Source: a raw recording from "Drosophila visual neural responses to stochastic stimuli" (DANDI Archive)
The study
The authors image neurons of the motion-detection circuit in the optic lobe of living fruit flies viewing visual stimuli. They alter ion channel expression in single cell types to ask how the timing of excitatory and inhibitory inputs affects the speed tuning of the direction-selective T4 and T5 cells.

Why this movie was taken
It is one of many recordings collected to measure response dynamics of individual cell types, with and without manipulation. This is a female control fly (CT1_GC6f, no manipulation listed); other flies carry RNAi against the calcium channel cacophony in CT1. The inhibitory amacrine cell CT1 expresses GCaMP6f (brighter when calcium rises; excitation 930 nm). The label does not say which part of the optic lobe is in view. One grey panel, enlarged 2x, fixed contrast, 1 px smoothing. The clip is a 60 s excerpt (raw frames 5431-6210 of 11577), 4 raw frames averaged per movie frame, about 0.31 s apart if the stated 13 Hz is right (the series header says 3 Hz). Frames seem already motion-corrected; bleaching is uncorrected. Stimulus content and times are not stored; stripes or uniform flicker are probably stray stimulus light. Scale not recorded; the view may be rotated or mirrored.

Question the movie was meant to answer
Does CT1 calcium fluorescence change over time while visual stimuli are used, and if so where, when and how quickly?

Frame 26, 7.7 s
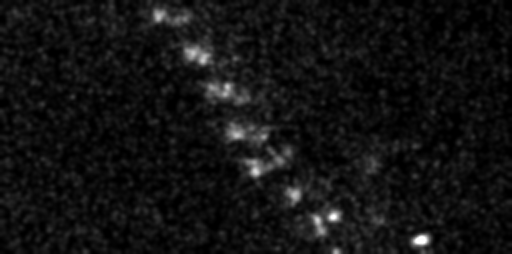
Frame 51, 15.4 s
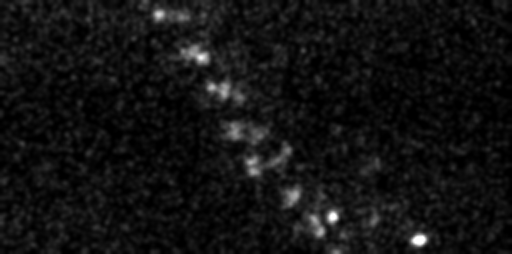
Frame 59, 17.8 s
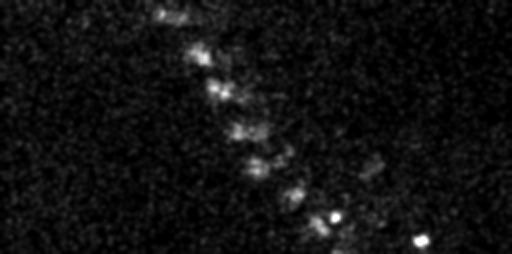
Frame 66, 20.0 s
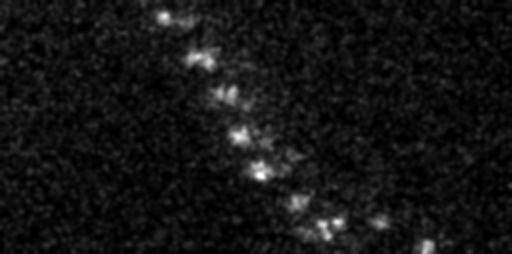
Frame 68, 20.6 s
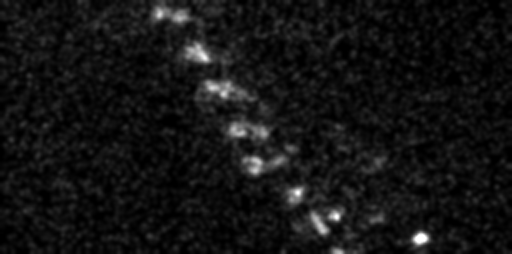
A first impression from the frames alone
Every column loses calcium signal together about every ten seconds, with a sharp fall and slower recovery. Seen: the row dims as a unit near 4.9, 15.1, 25.5, 35.4, 45.5 and 56.3 s. The intervals are about 9.9-10.8 s. Most of the fall takes under about a second, while recovery takes seconds, and no terminal visibly leads. The far and compact spots largely hold, so laser power or loss of focus explains it poorly. Known: CT1 terminals are reported to act as separate electrical units, so zero-lag agreement points to common visual input rather than spread along the cell. Inference: a repeating full-field or wide-field stimulus lowers CT1 calcium, either by withdrawing its preferred contrast or by active suppression. Decay of GCaMP6f would normally make falls the slower phase, so the slow recovery probably reflects the circuit or the stimulus and not the indicator. An internal state rhythm is not excluded, because stimulus times are missing.

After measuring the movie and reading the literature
CT1 terminals dim together around flicker onset
In one fly, all seven imaged terminals of the inhibitory CT1 cell lost about a fifth of their calcium signal six times, about every ten seconds, near the time when stray light suggests a flickering visual stimulus switched on; two other control flies did not show a repeated drop.

What cannot be tested comes first: stimulus times, imaging layer, a calcium-independent channel and a dark recording are missing, and my attempt to recover the terminals' ON/OFF sign from stray light gave nothing above noise. Cause is therefore inferred.

The dimming itself is real in this one clip. All seven CT1 terminals lose signal at all six listed times (42 of 42; mean 14-27%), with a 10.0-s period that red noise did not match in 2000 trials. They move together to within a 0.31-s frame. Tissue depth changes are visible in two compact spots, but those spots lack the rhythm, and neither depth regression nor leaving out registration removes the dips. Each movie frame averages four raw frames, which blurs events below about 0.3 s and can hide short lags but cannot create a ten-second cycle; a single imaging plane leaves a small stimulus-locked movement possible; and a 60-s excerpt gives only six cycles of one fly.

The missing clock is partly in the movie. Empty tissue flickers with stray stimulus light in blocks of about 5 s, repeating every 10.25 s. The signal is 11.6% below average in the first 1.8 s of a block and 7.4% above just after it, which makes an internal rhythm unlikely. But in 4 of 6 cycles the signal is already down 0.3-1.8 s before flicker is plainly visible, and it declines slowly in the quiet half. Phase lock is shown; flicker onset as trigger is not. The sharp-fall, slow-recovery shape is an average: only 3 of 6 falls take under a second, and two cycles are symmetric.

The claim that such a stimulus lowers CT1 calcium does not extend beyond this fly. One control brightens in 6 of 6 blocks; another is mixed, with small early drops in some epochs and rises in others; neither shows a repeated dip. The mixed one probably saw the same noise sequence (p = 0.008), yet its CT1 signal over that stretch is uncorrelated with this fly's.

The best account is an ordinary visual response to repeated noise blocks: either the fixed start of the noise or a wide-field contrast change. CT1 decrements to light of the non-preferred sign were reported with local bars (PMC8371135), and noise surrounds suppress related cells (PMC10256145). What remains new is small: a shared block-locked fall in one fly. The source paper could not be opened, so it may already plot this. Aligning raw data with stimulus files, by layer, would settle it.

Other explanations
(a) Internal rhythm that merely shares the period: against, six cycles in phase with the background clock; for, fall leads visible flicker in 4 of 6. The stray light may miss the first low-amplitude or near-mean frames, which would explain the lead; 5%. (b) Depth or stimulus-locked movement: against, regression, silent depth spots and unregistered trace; no calcium-independent channel exists, so not excluded; 7%. (c) Stray light or laser: against, mean background steady; single frames swing by several units (up to about 7) v a loss of about 30 in terminals; 2%. (d) Ordinary response to a fixed dark or bright start of a frozen noise block or a luminance change between blocks: for, likely frozen noise and background -0.8 units in the first 0.6 s; against, no consistent dark frame by cycle; 40%. (e) Suppression by wide-field contrast with adaptation: for, recovery within the block and peak after it; against, other controls do not dim; 35%. (f) Different layer, receptive field position or fly state explains the sign difference: untested. It can combine with d or e. Common input fits the synchrony but electrical separation of terminals was not tested.

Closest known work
Nearest opened: PMC8371135 (passages). CT1 lobula terminals with GCaMP6f rise to OFF bars and fall to ON bars at the same place, and rise to ON in surrounding places. Same: visually evoked CT1 decrement. Differs: local bars, no noise blocks. PMC10256145 (opened, passages): dynamic surrounds suppress and speed Tm3 and other columnar responses; describes Matulis et al. 2020 as using full-field binary noise that switches between low and high contrast. Differs: not CT1. Matulis 2020 not opened. PMC11450186 (opened): no CT1 mention. PMC13211874 (opened, passages): CT1 only as possible inhibition. Left as new: at most a row-wide CT1 fall locked to noise blocks in one fly, absent as a repeated dip in two controls.

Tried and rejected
Depth/shift regression and registration as cause: dips survive both. Mean stray light as cause: rejected. Light kernel within flicker blocks: no causal lag above twice the shuffled SD in the main movie, and an acausal lag nearly as large (-1.9 against a 2-SD bar of 2.1), so ON/OFF sign unassigned. Raw correlation with background is contaminated by light leak and not used. Control v RNAi comparison: clips cover different protocol parts, one moves strongly. First visible flicker frame as the onset: scatters by over a second, so the fitted periodic clock was used; this fit does not prove that the fall follows flicker onset. Frozen-noise match: its second-best lag in a wide scan reached 0.40, with fewer frames.

